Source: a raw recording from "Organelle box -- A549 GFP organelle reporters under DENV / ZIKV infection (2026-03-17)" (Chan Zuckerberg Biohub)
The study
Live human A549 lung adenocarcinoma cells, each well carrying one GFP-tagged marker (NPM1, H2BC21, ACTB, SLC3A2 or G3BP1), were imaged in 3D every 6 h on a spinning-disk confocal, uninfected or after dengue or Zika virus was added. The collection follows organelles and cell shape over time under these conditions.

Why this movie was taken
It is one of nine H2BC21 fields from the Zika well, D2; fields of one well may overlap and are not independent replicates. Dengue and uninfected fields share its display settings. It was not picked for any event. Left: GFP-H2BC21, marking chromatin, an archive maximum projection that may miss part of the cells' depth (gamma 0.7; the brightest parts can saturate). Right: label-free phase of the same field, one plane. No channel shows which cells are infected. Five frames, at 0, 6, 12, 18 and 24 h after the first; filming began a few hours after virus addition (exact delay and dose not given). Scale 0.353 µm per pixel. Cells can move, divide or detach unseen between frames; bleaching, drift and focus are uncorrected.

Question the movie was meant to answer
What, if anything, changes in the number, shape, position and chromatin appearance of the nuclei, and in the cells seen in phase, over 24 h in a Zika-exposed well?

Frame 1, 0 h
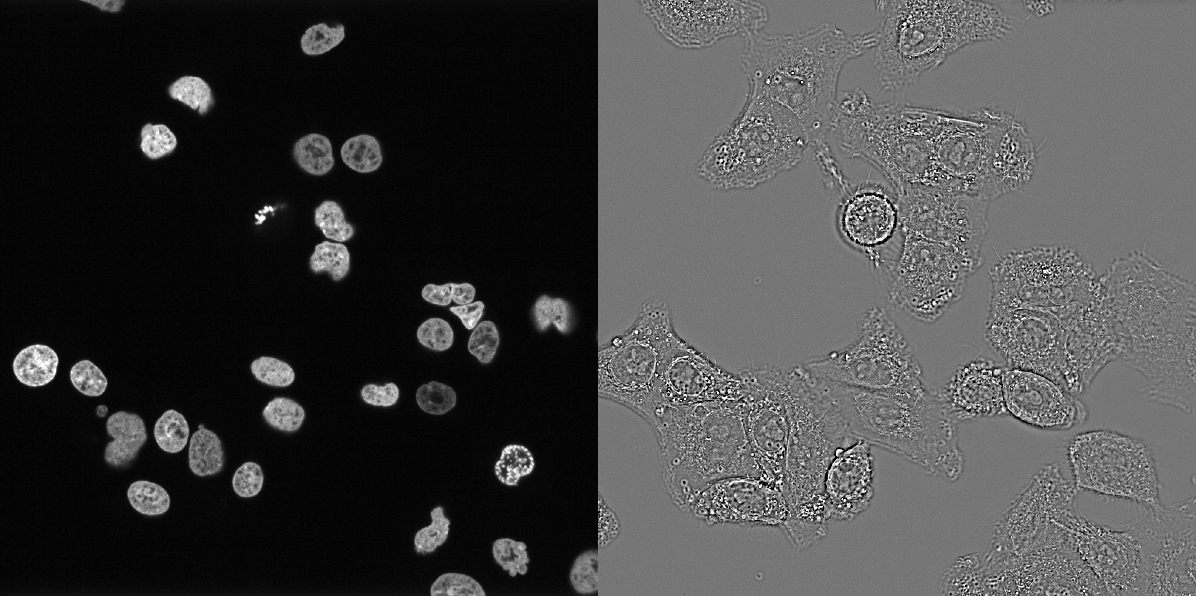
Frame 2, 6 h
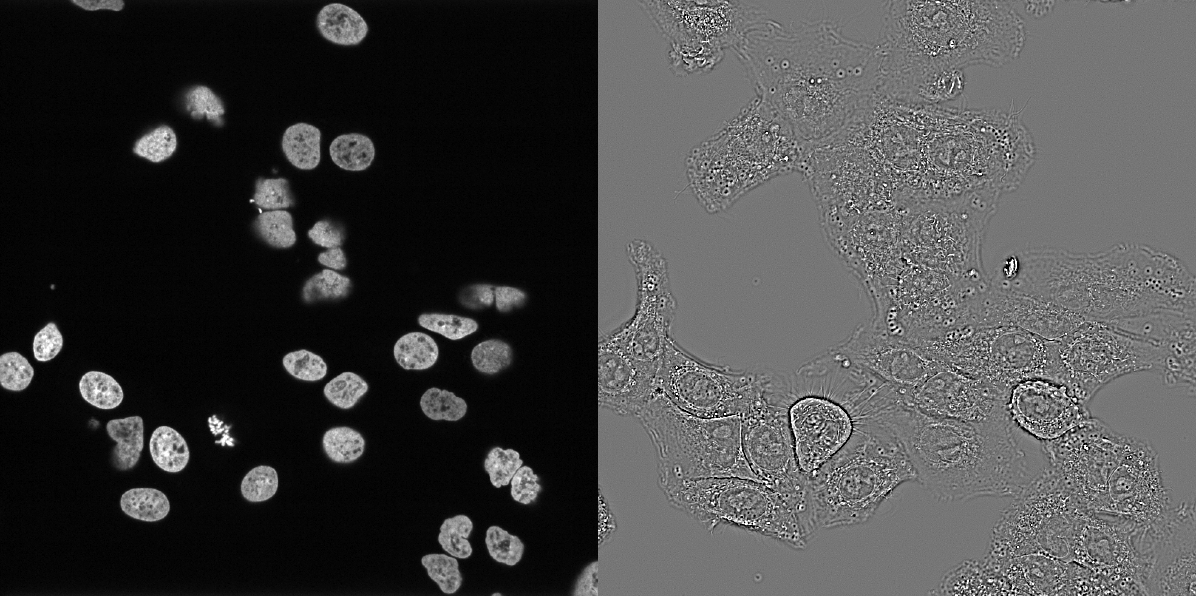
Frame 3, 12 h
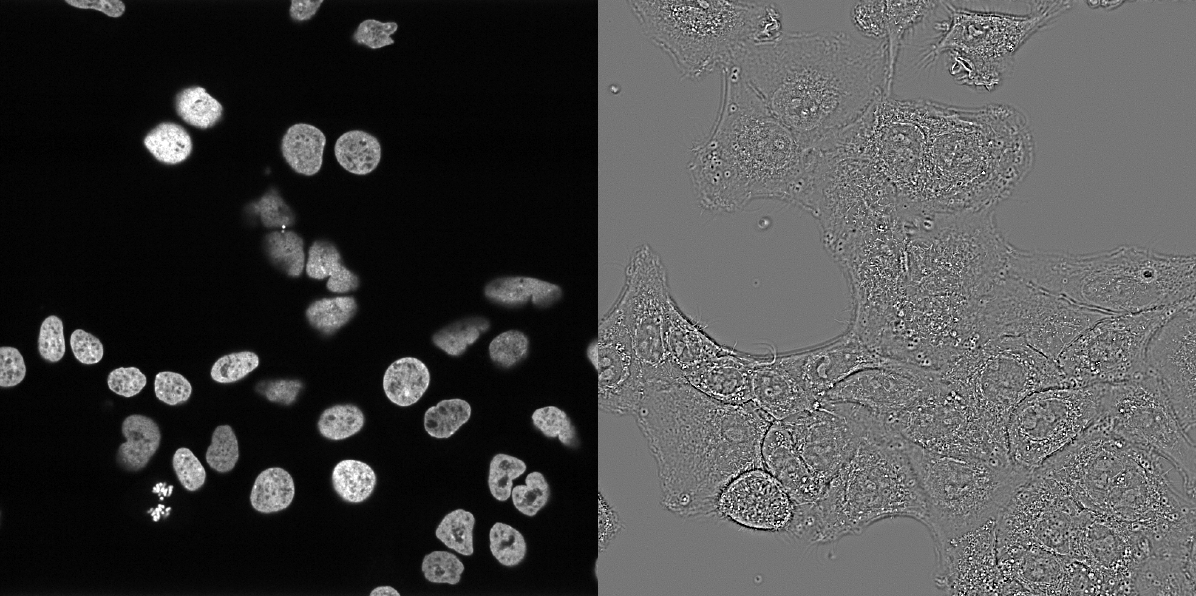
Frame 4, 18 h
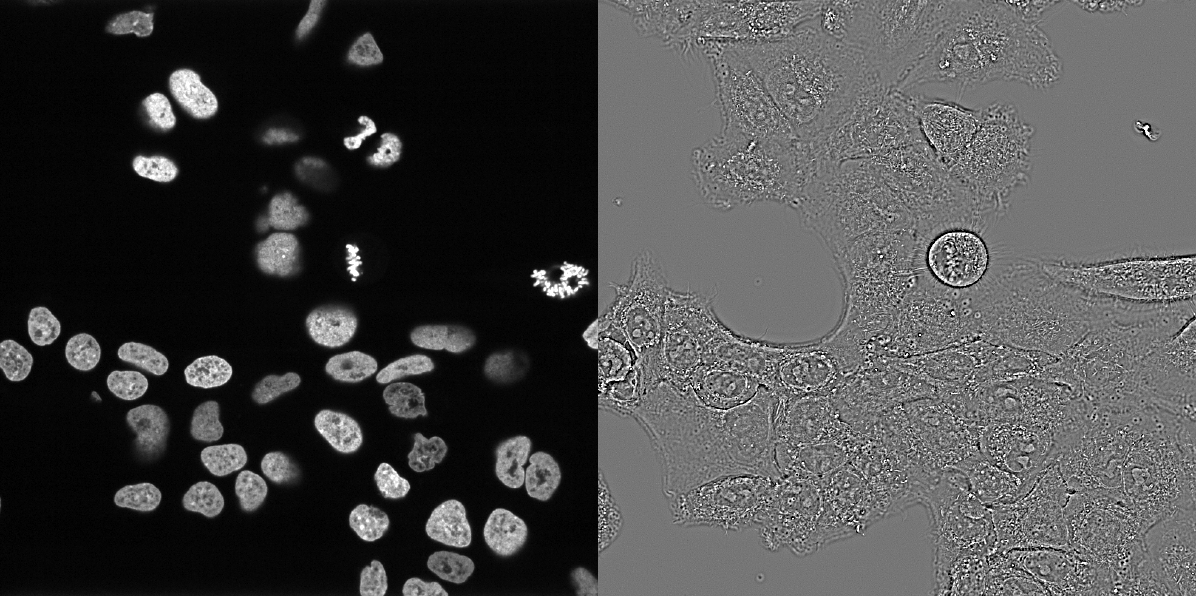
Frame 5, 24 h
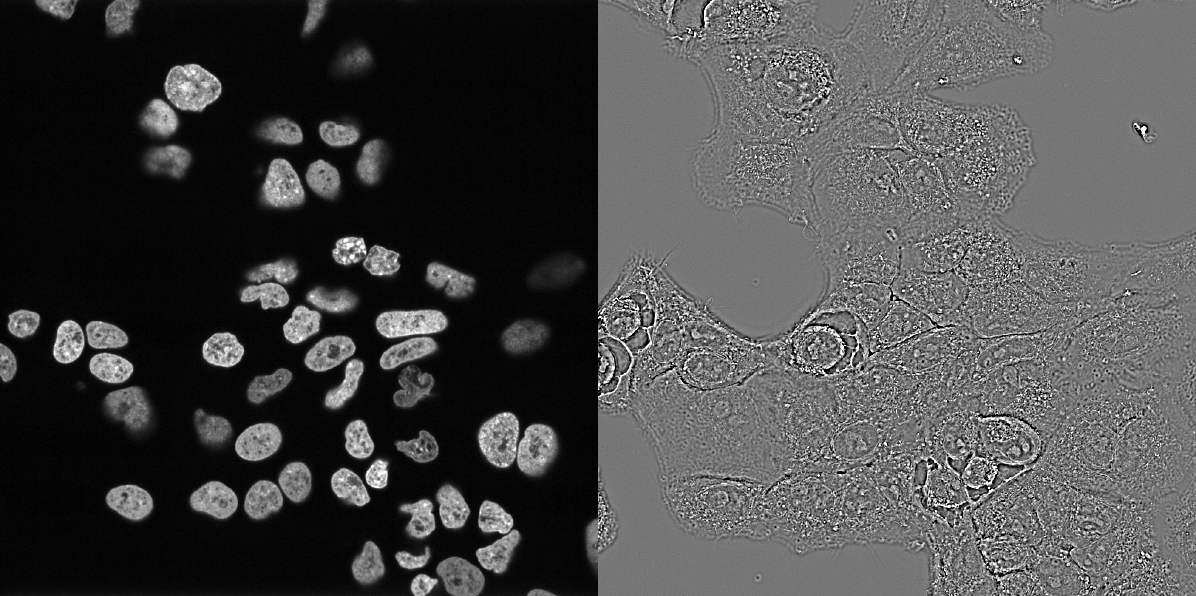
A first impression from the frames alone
Dim probable sister nuclei become more curled after division, each around granular cytoplasm. Seen: one dim, notched nucleus at 12 h gives way to two ragged, folded dim nuclei at 18 h. By 24 h both are hooked or crescent-like, with thin chromatin rims and dark gaps, and phase shows granular cytoplasm at each hollow side. Known: daughters normally smooth as they re-expand, and flavivirus ER replication zones can indent nuclei. Inference: something in the cytoplasm, or a weak nuclear envelope, is deforming both sisters progressively. A viroplasm, a vacuole, failed envelope reassembly and squeezing by neighbours all remain possible. The prominent folding in both sisters suggests a cause inherited through division.

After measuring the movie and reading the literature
Two sister nuclei fold after cell division
In one cell of a Zika-exposed culture, a faintly labelled smooth nucleus was replaced by two equally faint, notched nuclei, one of which became clearly more folded over the next six hours; the cause is unknown and folded nuclei also occur without virus.

The decisive tests, viral antigen and lamin or ER staining in these cells, cannot be run here, so the cause is untested. What is seen is one probable division.

A faintly labelled A549 nucleus is smooth at 0, 6 and 12 h (solidity 0.97; deepest notch 0.7 µm at 12 h). At 18 h two equally faint nuclei lie in its place. Their summed GFP (62.0, then 50.8, against 49.7 in the mother) and near-equal shares make division the natural reading, though mitosis fell between frames. Both are notched at 18 h (0.913 and 0.923). By 24 h the upper one is deeply folded (0.851, cleft 4.6 µm); the lower is hooked but little more concave (0.893; 1.6 to 2.1 µm) and only 9th lowest of 49 in its field. Progression is thus clear in 1 of 2. Both also shrink in projected area. The outlines are sharp and unsaturated, but a maximum projection could exaggerate a hook or fold.

The granular hollow is present in 1 of 2. The lower nucleus cradles a dense mass. The upper cleft is smoother than the cytoplasm around it (ratio 0.72), with granules along another flank; a single phase plane could miss material at another depth.

A Zika link is only a hint. ZIKV_7 has two other dim, folded neighbours, present from 0 h and of unknown origin. Dim probable sister pairs in an uninfected field are mildly notched at most. Low-solidity objects at 18-24 h number 30/296 Zika, 4/93 dengue and 5/158 uninfected (p=0.009), but a stricter cutoff gives p=0.09. Shuffled visual scoring at 24 h gives 25/153, 6/47 and 7/86 (p=0.079; 0.155 without these two cells). There is one well per condition, with repeated cells and possibly overlapping fields. Pocket granularity shows no enrichment in any condition, and dimness does not predict folding.

The best explanation is ordinary division of a low-expressing cell whose daughters have irregular nuclei deformed by local mechanics. A viral compartment remains a real rival: Zika replication vesicles cluster beside A549 nuclei within a vimentin cage (PMC13288479). Vimentin also gathers at nuclear concavities without virus and drives TGF-beta-induced dysmorphia in A549. A post-mitotic envelope defect fits the smooth mother and two notched daughters but has no direct support.

No source paper exists, and I found no report of progressive sister-nucleus folding under Zika. What is left as new is one sister pair's time course. The next step is antigen and lamin staining of the same cells, with every field scored blind.

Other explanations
1. Perinuclear Zika replication compartment or aggresome-like cluster indenting the nuclei: about 25%. For: Zika replication vesicles cluster on one side of the nucleus in A549; 1 of 2 hollows holds a dense mass; solidity <0.88 at 18-24 h in 30/296 Zika, 4/93 dengue, 5/158 uninfected objects (Zika v uninfected p=0.009), against 2/79 v 4/40 at 0 h. At the cutoff 0.85 the same test gives 17/296 v 3/158, p=0.09; at 0.90, 43/296 v 10/158, p=0.009. Against: one well per condition, cells counted at two times, fields may overlap, so these p values overstate certainty; masked-label scoring at 24 h gave 25/153 v 7/86 (p=0.079; 0.155 without the targets), with dengue 6/47; 1 of 2 hollows has no granules; pockets of concave nuclei are no more granular than the ring around them in any condition (0.98 in 47 Zika, 1.00 in 11 dengue, 0.99 in 19 uninfected); infection is unmarked.
2. Defective nuclear envelope or lamina after mitosis: about 12%. For: 2 of 2 daughters notched, mother smooth, small protrusions at 18 h, a chromatin-poor lobe in the upper one at 24 h. Against: equal GFP, no micronucleus or bridge seen; no envelope marker.
3. Early compaction or death: about 4%. For: projected area and total GFP fall between 18 and 24 h. Against: nucleoli and chromatin texture remain.
4. Pure segmentation, focus or projection artefact: about 2%.
Virus-independent vimentin or centrosome-linked indentation is counted within the best explanation.

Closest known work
Nearest opened: PMC13288479 (opened by passages). Zika and West Nile replication vesicles cluster on one side of the nucleus at the MTOC in A549, aggresome-like with a vimentin cage. Same: virus, cell line, one-sided perinuclear mass. Differs: the passages read concern vesicle clustering, not nuclear shape or daughters. Left as new: only the time course of one sister pair, with infection unknown.
PMC11647624 (opened by passages): vimentin at nuclear concavities; A549 nuclear dysmorphia with TGF-beta. Same: concave nuclei, A549. Differs: no virus, no tracking through division.
PMC8699624 (opened by passages): Zika viroplasm compacts by 24 h; the few mitoses seen had normal bipolar spindles and cytokinesis. Differs: astrocytoma; no sister-nucleus folding in the passages read.
PMC10754076 (opened by passages): live Zika ER compartments grow and converge, 50-300 µm2. No nuclear deformation in the passages read.
PMC13517270 (opened by passages): NS3 builds a compartment; no nuclear deformation in the passages read.
PMC9640912 (opened by passages): live ER reporter in dengue; no nuclear folding in the passages read.
PMC5340982 (tried, not in the open collection): Cortese et al. 2017 from memory, said to show Zika factories and kidney-shaped nuclei; a lead only.

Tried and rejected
Dimness as a general marker of folding: rejected (correlation of mean GFP with solidity at 18-24 h -0.08, 0.34 and 0.00 in ZIKV_4, 7 and 3; -0.09 dengue; -0.11 and 0.18 uninfected). Among dim nuclei at 24 h, indented ones were 6/29 Zika (two are the targets), 2/10 dengue and 1/15 uninfected: too few to decide.
Granular pocket as a general feature of concave nuclei: no enrichment in any condition. The measure gave only 1.15 for the lower target, where a mass is visible, so its null is weak.
Early segmentations over-split nuclei or merged the upper target with its neighbour and were replaced; some split or joined nuclei remain in the counts.
The shuffled gallery was scored once, by one scorer, and not fully blind: several Zika nuclei were recognisable. Twelve mitotic, dying or blurred crops were excluded.
uninfected1_4 had no usable nuclei at frames 2-3; uninfected1_6 was dim at frame 2. No lineage-matched series of uninfected daughters was measured.

